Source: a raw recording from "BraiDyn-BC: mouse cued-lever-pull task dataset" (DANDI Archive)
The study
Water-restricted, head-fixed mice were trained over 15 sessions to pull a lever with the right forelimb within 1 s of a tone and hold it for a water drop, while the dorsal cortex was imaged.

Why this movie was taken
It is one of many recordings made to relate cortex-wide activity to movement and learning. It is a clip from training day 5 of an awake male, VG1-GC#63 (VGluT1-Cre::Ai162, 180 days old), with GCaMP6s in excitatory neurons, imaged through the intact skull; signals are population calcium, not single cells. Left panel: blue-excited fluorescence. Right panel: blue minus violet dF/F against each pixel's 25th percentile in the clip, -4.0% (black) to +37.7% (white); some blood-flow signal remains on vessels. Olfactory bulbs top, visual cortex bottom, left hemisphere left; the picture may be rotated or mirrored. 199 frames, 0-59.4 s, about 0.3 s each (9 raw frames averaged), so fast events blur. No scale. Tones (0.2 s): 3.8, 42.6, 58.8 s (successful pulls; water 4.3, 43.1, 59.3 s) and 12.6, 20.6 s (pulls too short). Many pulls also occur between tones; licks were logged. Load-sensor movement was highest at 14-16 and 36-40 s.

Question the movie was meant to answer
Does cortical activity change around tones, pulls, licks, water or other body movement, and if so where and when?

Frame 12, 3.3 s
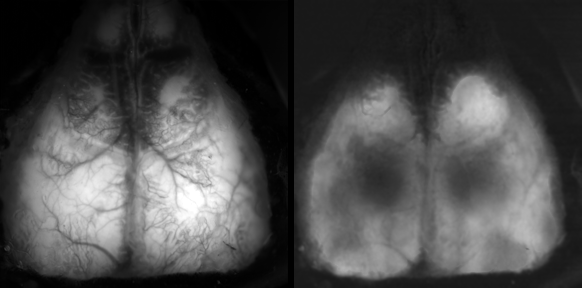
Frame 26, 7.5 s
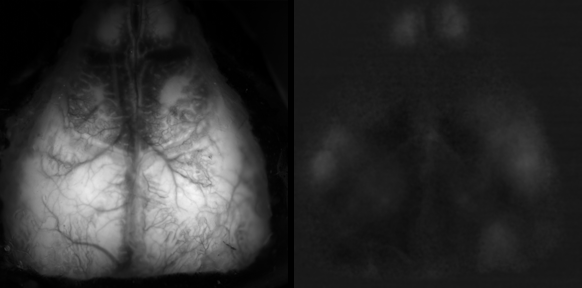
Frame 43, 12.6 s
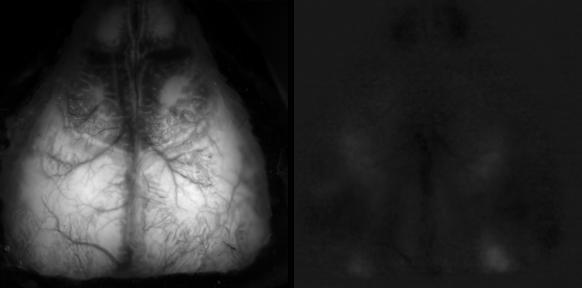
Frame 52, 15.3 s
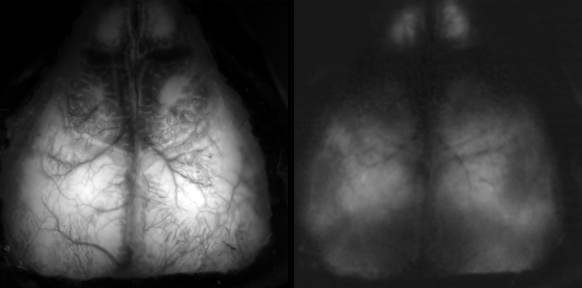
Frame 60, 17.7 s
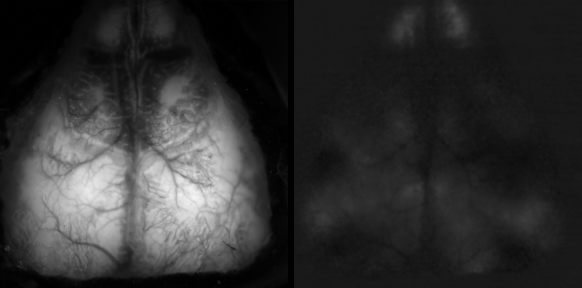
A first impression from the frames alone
Pull-free bursts leave out the same central discs that dominate during movement. Seen in frames: at 3.3 s much of dorsal cortex is strongly active around two well-bounded dim central discs; notes report a close repeat at 27.9 s, and at 42.0-42.3 s a frontal-lateral version stops at a fairly sharp rear border. At 44.1 s the same discs are among the most active places, so the two states are nearly opposite there. No pull or lick is logged for the bursts, which rise within one frame and fade quickly for GCaMP6s. Inference: one long-range network recruits cortex except primary limb or trunk areas, because limb feedback is absent or because those areas are actively excluded. Arousal, unlogged face movement and abnormal synchrony linked to the indicator line remain possible; the respected disc borders fit a network event better than uncontrolled spread.

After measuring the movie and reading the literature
Fast cortical bursts skip two movement-linked central patches
In two of four awake mice, some sudden flashes of activity across much of the upper brain surface leave two central patches relatively dim, with or without a lever pull, while the same region is relatively brightest when the body moves more.

What could not be tested comes first: no 30-Hz traces, face or pupil video, or electrical recording was available, so cause and mechanism remain inference.

The bursts are real. At 3.3 and 27.9 s most of dorsal cortex brightens 14-15% dF/F within one 0.3-s frame, while two central patches rise 4-6% at their centres; the maps correlate at 0.92. At 44.1 s, during pulling and licking, the patches are among the brightest cortex. Violet is flat and olfactory bulbs barely change. The patches have a 1.45 times brighter baseline, so dF/F exaggerates the sparing, but the absolute change is still only about 0.6 of the surround. Borders are graded.

'Pull-free' is not what sets them apart: 8 of 13 sparing onsets overlap a pull. Nor do all fast rises spare the patches: 8 of 23 do in this clip, 3 of 14 in the same mouse on day 2, and 6 of 17 in mouse 78, together 17 of 54 in two mice; 0 of 11 do under anaesthesia, where rises are slower and smaller. Mice 87 and 60 were not measured for sparing, and none is clear by eye.

The stronger result is a movement link. Load-sensor movement correlates with disc minus surround at 0.61-0.65 in those three clips, and no circular shift of 29 equals it in any. A map made without reference to the burst discs shows a bilateral central region relatively raised with load in all five awake clips, four mice. That region is wider than the discs. The size of the fastest rise does not follow load. Counter-evidence: sparing also occurs during high load (15.6 s, load 4.2), and discs and surround usually rise together at zero lag.

My best account is two overlapping physiological signals: a fast frontal-lateral-posterior recruitment, and a central, presumably limb/trunk somatosensory, signal following body movement. Limb cortex tracking movement is published, as is broad activation at locomotion onset followed by S1 dominance. What remains new is that fast bursts leave the core of this region relatively dim.

The main rival is abnormal synchrony of the indicator line. Size, symmetry and a rate near 0.1 Hz resemble Steinmetz 2017, but widths form a continuum, maps vary and many bursts accompany pulls. The dataset paper says no aberrant activity was seen, in a figure I could not view. Active inhibition is possible but rests on outright disc falls in 2 of 17 rises in one mouse.

Averaging cannot create the spatial pattern but hides onset order and true width. Full-session 30-Hz detection aligned to the archived face and pupil videos is the next test; electrical recording would settle whether any burst is interictal.

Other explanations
1. Interictal-like activity of the indicator line, about 25%. For: over 10% dF/F, bilateral, one-frame onset, 6 of 20 main-clip peaks with prominence at least 8% and width at most 0.8 s, about 0.1 Hz; none such under anaesthesia. Against: widths form a continuum (0.43-2.5 s), maps vary (r 0.28-0.73 with the template for the 11 events not defining it), 8 of 13 overlap pulls, mice 87 and 60 have no peak meeting that criterion, and the source paper reports none. No LFP.
2. Active inhibition of limb cortex, about 10%. For: discs fall outright in 2 of 17 mouse-78 rises (3.3 and 16.8 s). Against: discs still rise in all 8 sparing rises of the main clip and all 3 of day 2; decay after earlier movement would look like a fall. Light scattered from the surround could supply some of the small disc rise.
3. Haemodynamic, illumination or scaling artefact, under 3% as the whole cause: flat violet, near-flat bulbs, sparing persists in absolute blue.
4. Tone anticipation, about 2-5%: 2 of 5, 1 of 7 and 2 of 11 tones preceded by a sparing onset; circular-shift p=0.20, 0.36, 0.36, low power.

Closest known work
Nearest for the bursts: PMC5604087 (opened, passages), Steinmetz 2017. Same: large, brief, mostly bilateral, about 0.1-0.5 Hz, over 10% dF/F, strongest antero-laterally including somatosensory and motor cortex. Differs: distinct prominence/width cluster, LFP support, mainly Emx1-Cre/Ai93; Slc17a7-Cre;Ai95 0/7, Slc17a7-Cre;Camk2a-tTA;Ai93 1/5; Ai162 not in its incidence table; no limb sparing in passages read.
Nearest for the movement link: PMC11136495 (opened, passages): in an example session neurons most correlated with walking, pupil and whisking lie in M1, upper/lower-limb somatosensory and dorsal auditory areas, with lower values in barrel, nose and mouth. Differs: no one-frame bursts around spared discs in passages read.
PMC10120783 (opened, passages): widespread rise at spontaneous locomotion start, then S1 nodes most active in steady walking; no spared discs in passages read.
PMC5328594 (opened, passages): spontaneous sensorimotor motifs; no match seen. PMC13738511 (opened, only short text available): resting rotational dynamics and lever pulls; not this.
Left as new: only the combination, fast bursts leaving relatively dim the core of the movement-linked region, in 2 mice.

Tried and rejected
Light flash or blood flow: rejected. Display normalisation as sole cause: rejected, though it deepens the discs (0.6 in absolute blue against 0.4 in dF/F). Pull-free specificity: rejected, 8 of 13 overlap pulls. Tone anticipation: unsupported, low power. Whole-frame lag of discs: none, zero-lag peak. Separate narrow-peak cluster: not seen at this sampling. Poor calcium reporting in the discs: rejected by 44.1 s. Averaging: nine raw frames per frame and display quantisation cannot draw two dim discs, but averaging does blur duration and can merge a sequence (for example spread, or a burst then a pull) into one map; 'rises within one frame' is therefore an upper bound near 0.3 s. One-minute excerpts, chosen so that a tone falls near 3.8 s, prevent a session rate.

